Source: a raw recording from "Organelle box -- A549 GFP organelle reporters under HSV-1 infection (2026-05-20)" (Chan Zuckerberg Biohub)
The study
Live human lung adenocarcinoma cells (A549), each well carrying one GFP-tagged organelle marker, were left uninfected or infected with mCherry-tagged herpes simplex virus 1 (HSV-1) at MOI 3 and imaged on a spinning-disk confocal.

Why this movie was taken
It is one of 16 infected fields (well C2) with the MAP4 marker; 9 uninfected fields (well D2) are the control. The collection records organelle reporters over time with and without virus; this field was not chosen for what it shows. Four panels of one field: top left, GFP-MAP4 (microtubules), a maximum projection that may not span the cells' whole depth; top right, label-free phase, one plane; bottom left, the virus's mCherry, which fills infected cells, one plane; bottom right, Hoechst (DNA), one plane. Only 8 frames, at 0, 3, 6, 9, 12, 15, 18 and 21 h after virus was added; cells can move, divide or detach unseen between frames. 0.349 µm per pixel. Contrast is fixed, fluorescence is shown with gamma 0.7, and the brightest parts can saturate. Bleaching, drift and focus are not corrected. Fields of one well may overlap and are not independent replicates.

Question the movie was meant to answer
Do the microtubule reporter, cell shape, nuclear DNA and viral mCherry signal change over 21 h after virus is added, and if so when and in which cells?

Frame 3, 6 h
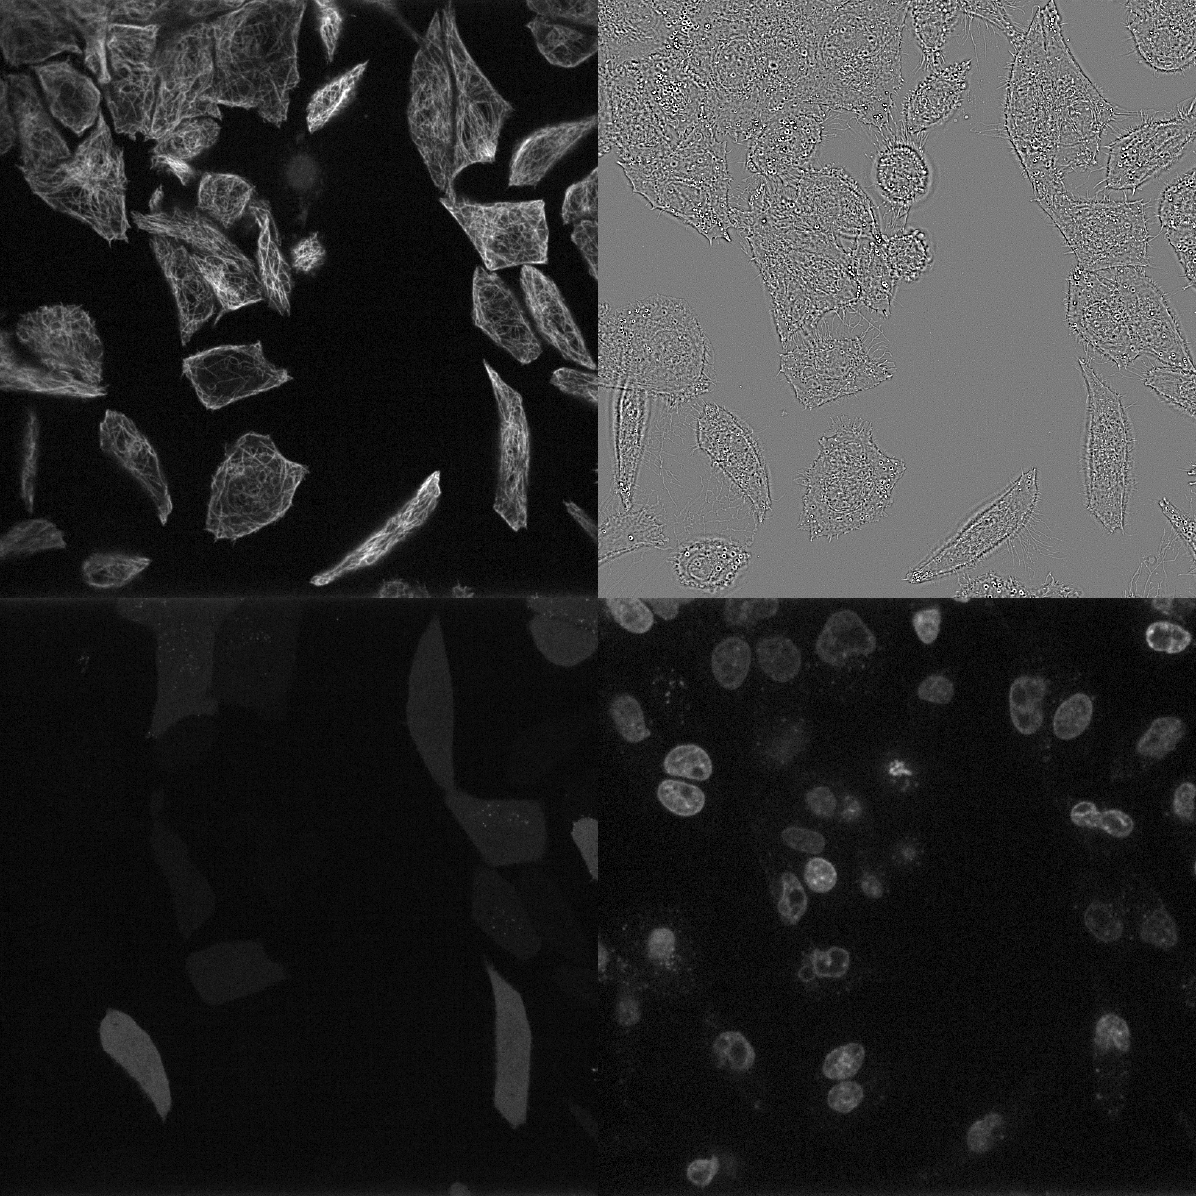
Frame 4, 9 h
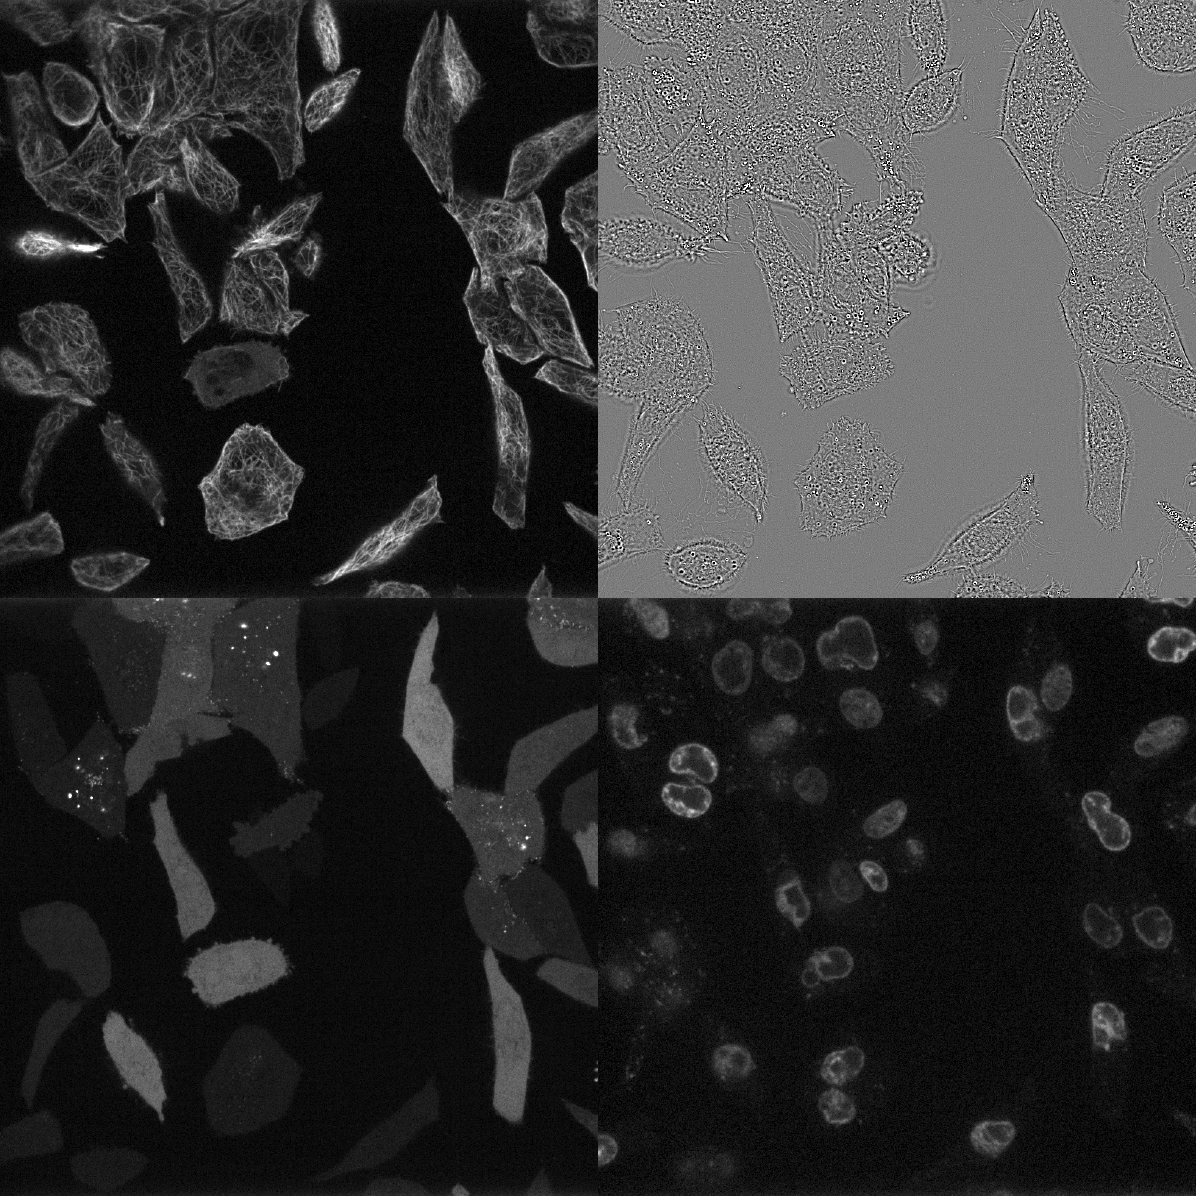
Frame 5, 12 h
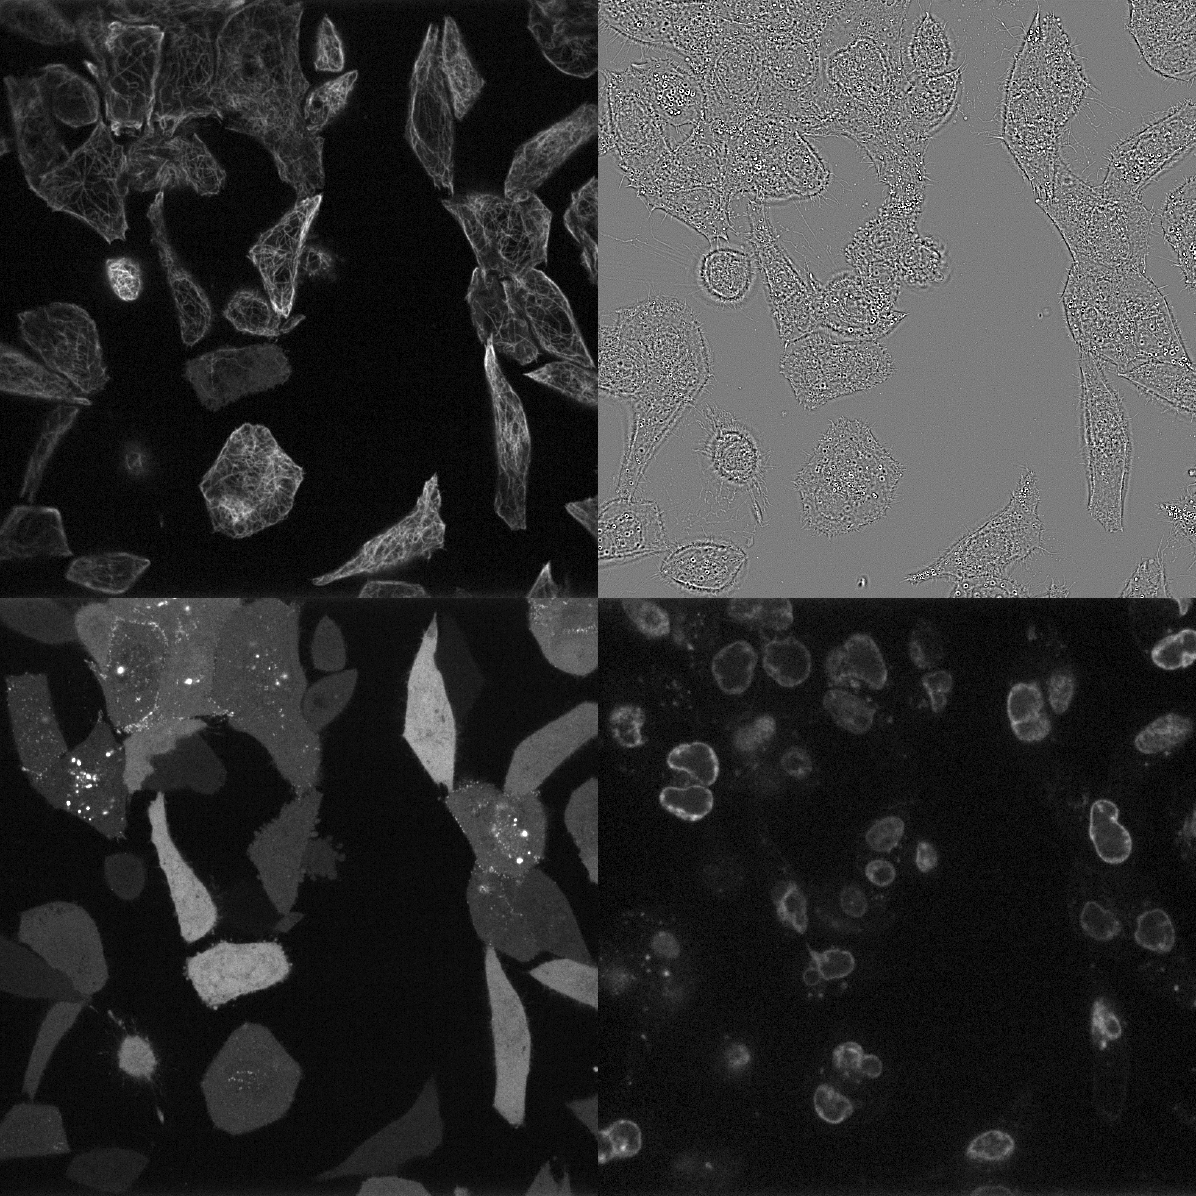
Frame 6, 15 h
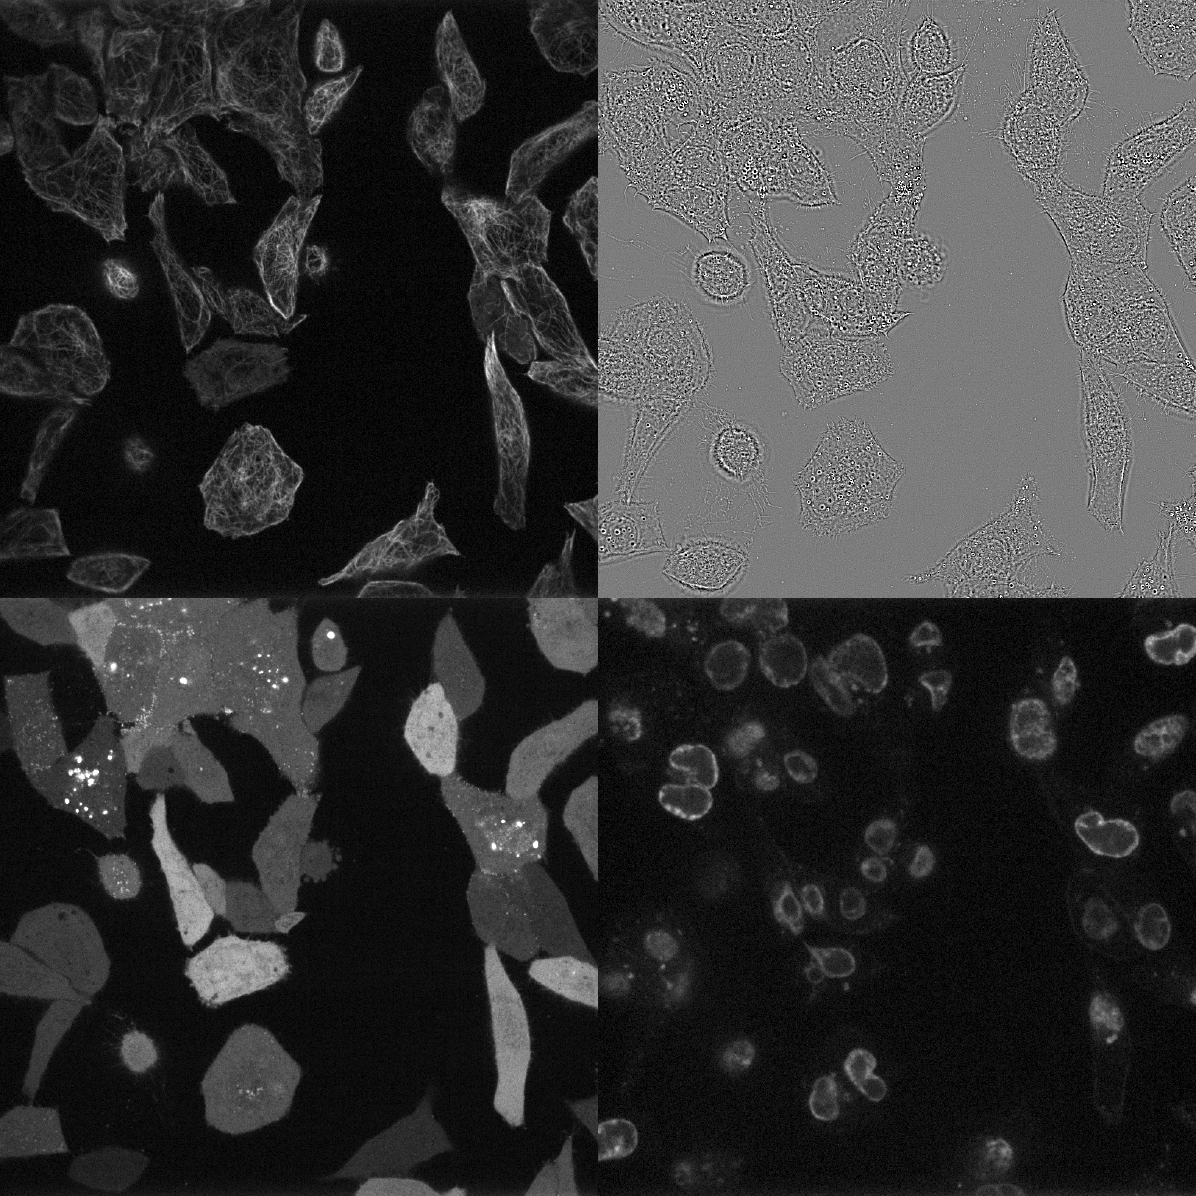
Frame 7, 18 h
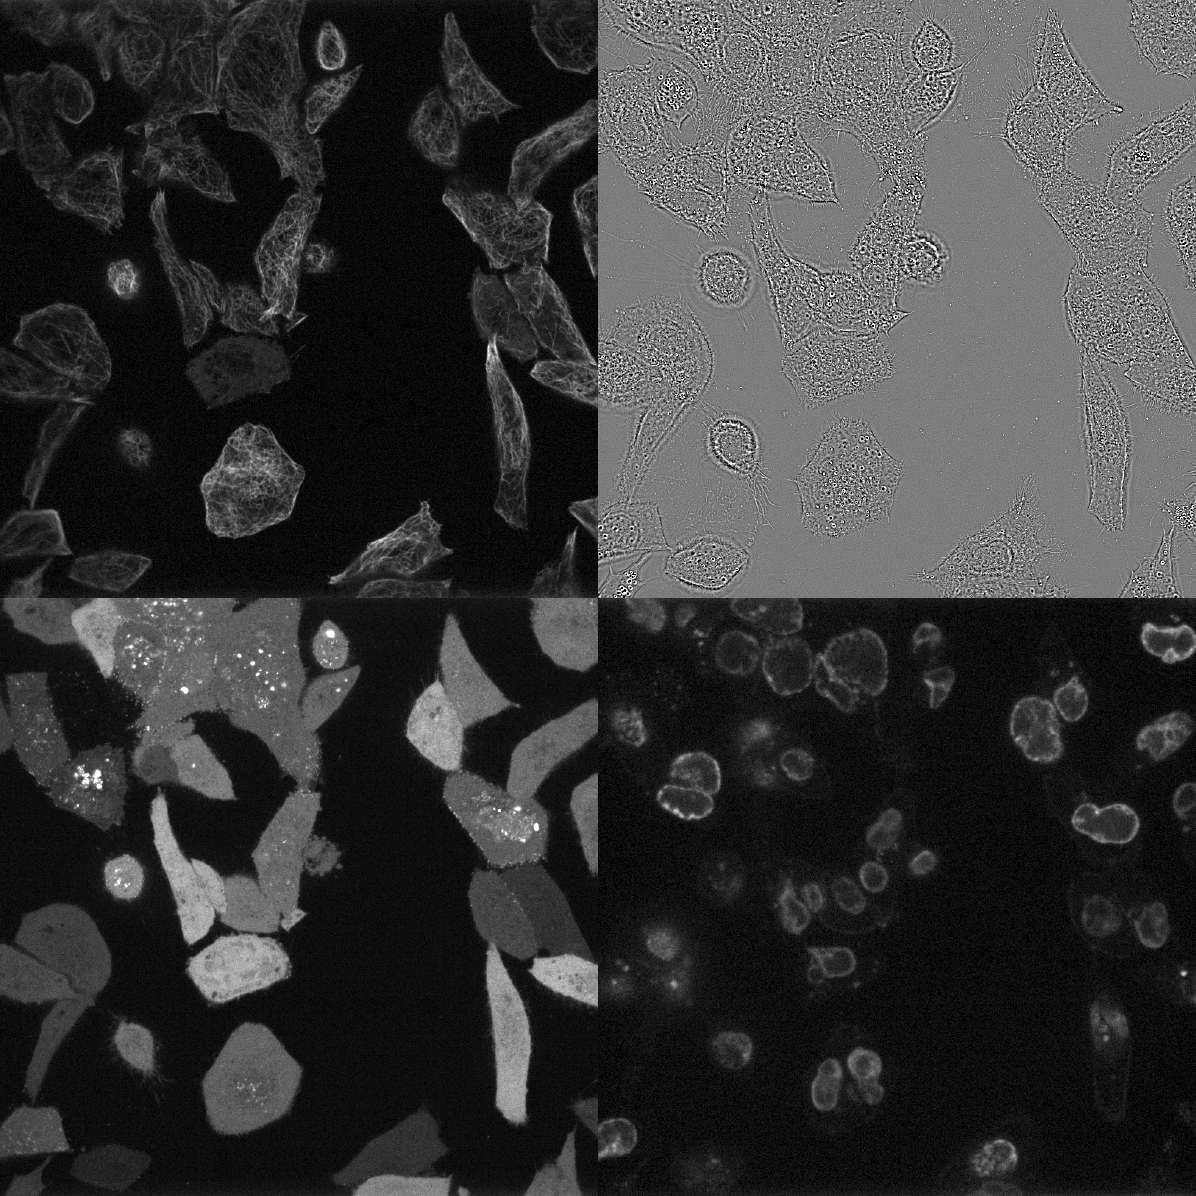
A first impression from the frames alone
Viral mCherry accumulates as growing puncta in a cell whose diffuse mCherry stays low, while the brightest cells are almost free of puncta. Seen: from 9 to 21 h this cell's bright mCherry bodies go from scattered to few, large and central. Its diffuse signal stays low while neighbours climb several-fold. The slender cell, the spindle and the rectangular cell do the reverse: strong diffuse signal with few or no bright puncta. Infected cells may therefore handle the reporter in two ways rather than along one dose series. Established: mCherry resists acid and proteases and can persist in lysosomes. Inference: the puncta-rich cells may be clearing viral protein by autophagy, restricting infection, or taking up material from neighbours, so their low diffuse signal could mark a poorly productive infection. Spread, strongly connected morphology is an alternative correlate.

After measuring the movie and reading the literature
One infected cell's red viral bodies overlie nuclei
In one herpes-infected cell the virus's red label gathers into bright bodies over and between two swollen nuclei with infection-type DNA changes, which argues against that cell having resisted infection, and across four fields of one well dim cells did not reliably have more such bodies.

What cannot be tested here comes first: the tag is unnamed, and there is no lysosome or capsid label, mCherry z-stack or yield measurement. The nuclear claim below is about one cell.

The bodies in that cell are real. mCherry appears at 9 h, already with bright spots, and by 18 h they have merged centrally, the largest growing from 28 to 430 px. Its diffuse signal is lower than in the three comparison cells at every time, yet rises about threefold against their 2.1-2.6-fold. In controls 0 of 399 nucleus observations had five or more spots.

The proposed meaning is not supported. At 9 h 13 of 13 peaks, and at 12 h 18 of 24, overlie its two nuclei; at 15-18 h the excess is no longer significant and a cluster sits in the cleft between them. Those nuclei swell, and their Hoechst edge-to-core ratio about doubles, the published companion of growing replication compartments (PMC6832731). Restriction is therefore unlikely for this cell, although output is unmeasured and an aggregated structural protein could still lower it.

This does not extend to all puncta. Pooled over four fields, 52 of 104, 144 of 369 and 233 of 548 spots near nuclei overlie them at 9, 15 and 21 h, little above the 0.35-0.42 expected, and two fields go against it. Margination tracks puncta at 9 and 15 h but not significantly at 12, 18 or 21 h, and bright puncta-free cells have rimmed nuclei too. Raised local GFP at cytoplasmic spots is unexplained.

Two reporter-handling classes are not shown. The sign of the diffuse-puncta relation follows the threshold: positive, negative, or absent with noise control (rho -0.17 to +0.06, all p>0.1). At 9-12 h the brightest third has few puncta despite 95-99% recovery, but so has the dimmest third. By 21 h recovery in the brightest third is 50%, so absence there is unreliable. One cell in field 3 has both puncta and strong diffuse signal.

Could the data format have made it? mCherry is one plane, not a projection, so bodies are not stacked from several depths by projection; but a body just above or below a nucleus would look nuclear, thickness and focus alter diffuse level, and saturation caps the flux. Gamma was inverted before measuring. These could create the brightness ranking, not the multi-pixel bodies.

The likeliest account is accumulated viral tagged protein. Nuclear aggregates of fluorescent VP26 that depend on tag, cell type and stage are already published (PMC3432071); only the unnamed A549 reporter is left as new.

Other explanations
1. Lysosomal/autophagic store in restricted infection (first reader): about 12% for the index cell. For: central clustering; mCherry survives in lysosomes (PMC3931630). Against: overlap with nuclei at 9-12 h and strong margination. Cytoplasmic spots have Hoechst hits above threshold in 0.00-0.16 against 0.03-0.09 nearby, no clear excess. Not excluded for cytoplasmic spots elsewhere; no lysosome marker.
2. Envelopment sites or exported particles: about 20% for the index cell, more likely for edge and junction puncta. For: bright junction line in field 3; extracellular spots reach 50 in field 3, maxima 12, 6 and 3 in the other infected fields, 0 in uninfected, but the uninfected background is only 6 and 0 kpx by 21 h against 112-143 in infected fields, so that late control is nearly empty. Against as sole account: 9 h peaks overlie nuclei.
3. Uptake from a neighbour: about 5% for the index cell. One donor-recipient pair in field 3: 3.9 and 2.9 spots per 1000 px within 60 px of the donor, 0 and 0.4 beyond; 21 spots. Perinuclear crowding confounds.
4. Optical or shared-channel effect: about 8%. Thickness and focus affect a single plane, and late detection falls in bright cells. Unexplained and against a purely viral reading of spots elsewhere: local GFP-MAP4 was higher at cytoplasmic spots than nearby in all 20 field-times tested, up to about 5-fold in field 7 (0.118 vs 0.020). Cell edges, retraction, thickness or bleed-through could do this. In the index region GFP at puncta was not raised.

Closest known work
NEAREST: PMC3432071 (opened, abstract and passages): fluorescent VP26 capsid-tag HSV-1 strains form nuclear aggregates depending on tag, cell type and progression of infection, often without capsids, impairing egress; mRFP-VP26 least. Same: viral fluorescent bodies at nuclei, varying with infection. Differs: our tag is unknown and fills the cytosol. Left as new: only that this A549 reporter shows such bodies beside a diffuse fill.
PMC12716837 (opened in part): gM-mCherry in juxtanuclear assembly compartments and extracellular particles; U2OS, defined envelope tag.
PMC11406995 (opened in part): mRFP-VP26 in nuclei, Golgi region and peripheral egress sites; Vero and MRC5.
PMC11265375 (opened in part): dispersed peripheral assembly in epithelial cells, one compartment in neuronal cells.
PMC6832731 (opened in part): chromatin margination with replication-compartment growth.
PMC6570482 (opened in part): extreme single-cell HSV-1 variability, cytoplasmic ICP4 foci, A549 included.
PMC10374626 (opened in part): cell-state heterogeneity.
PMC3931630 (opened in part): mCherry in lysosomes; no virus.
PMC11311385, PMC4929686 (not opened): autophagy restricting HSV-1.

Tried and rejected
Seeded region growing for the index cell gave unstable area; replaced by polygon. A check gave no output. Local absolute threshold counted texture in bright cells and gave a positive correlation; relative threshold builds in a negative one; neither decides. Control zeros in a check are by construction; a check is used instead. Hoechst colocalisation by shifts suggested overlap in field 3; excluding nuclei left little. First nuclear-overlap test used a polygon too close to the nuclei; redone. Nuclear position as a general rule rejected. Puncta against nuclear area: no consistent relation.

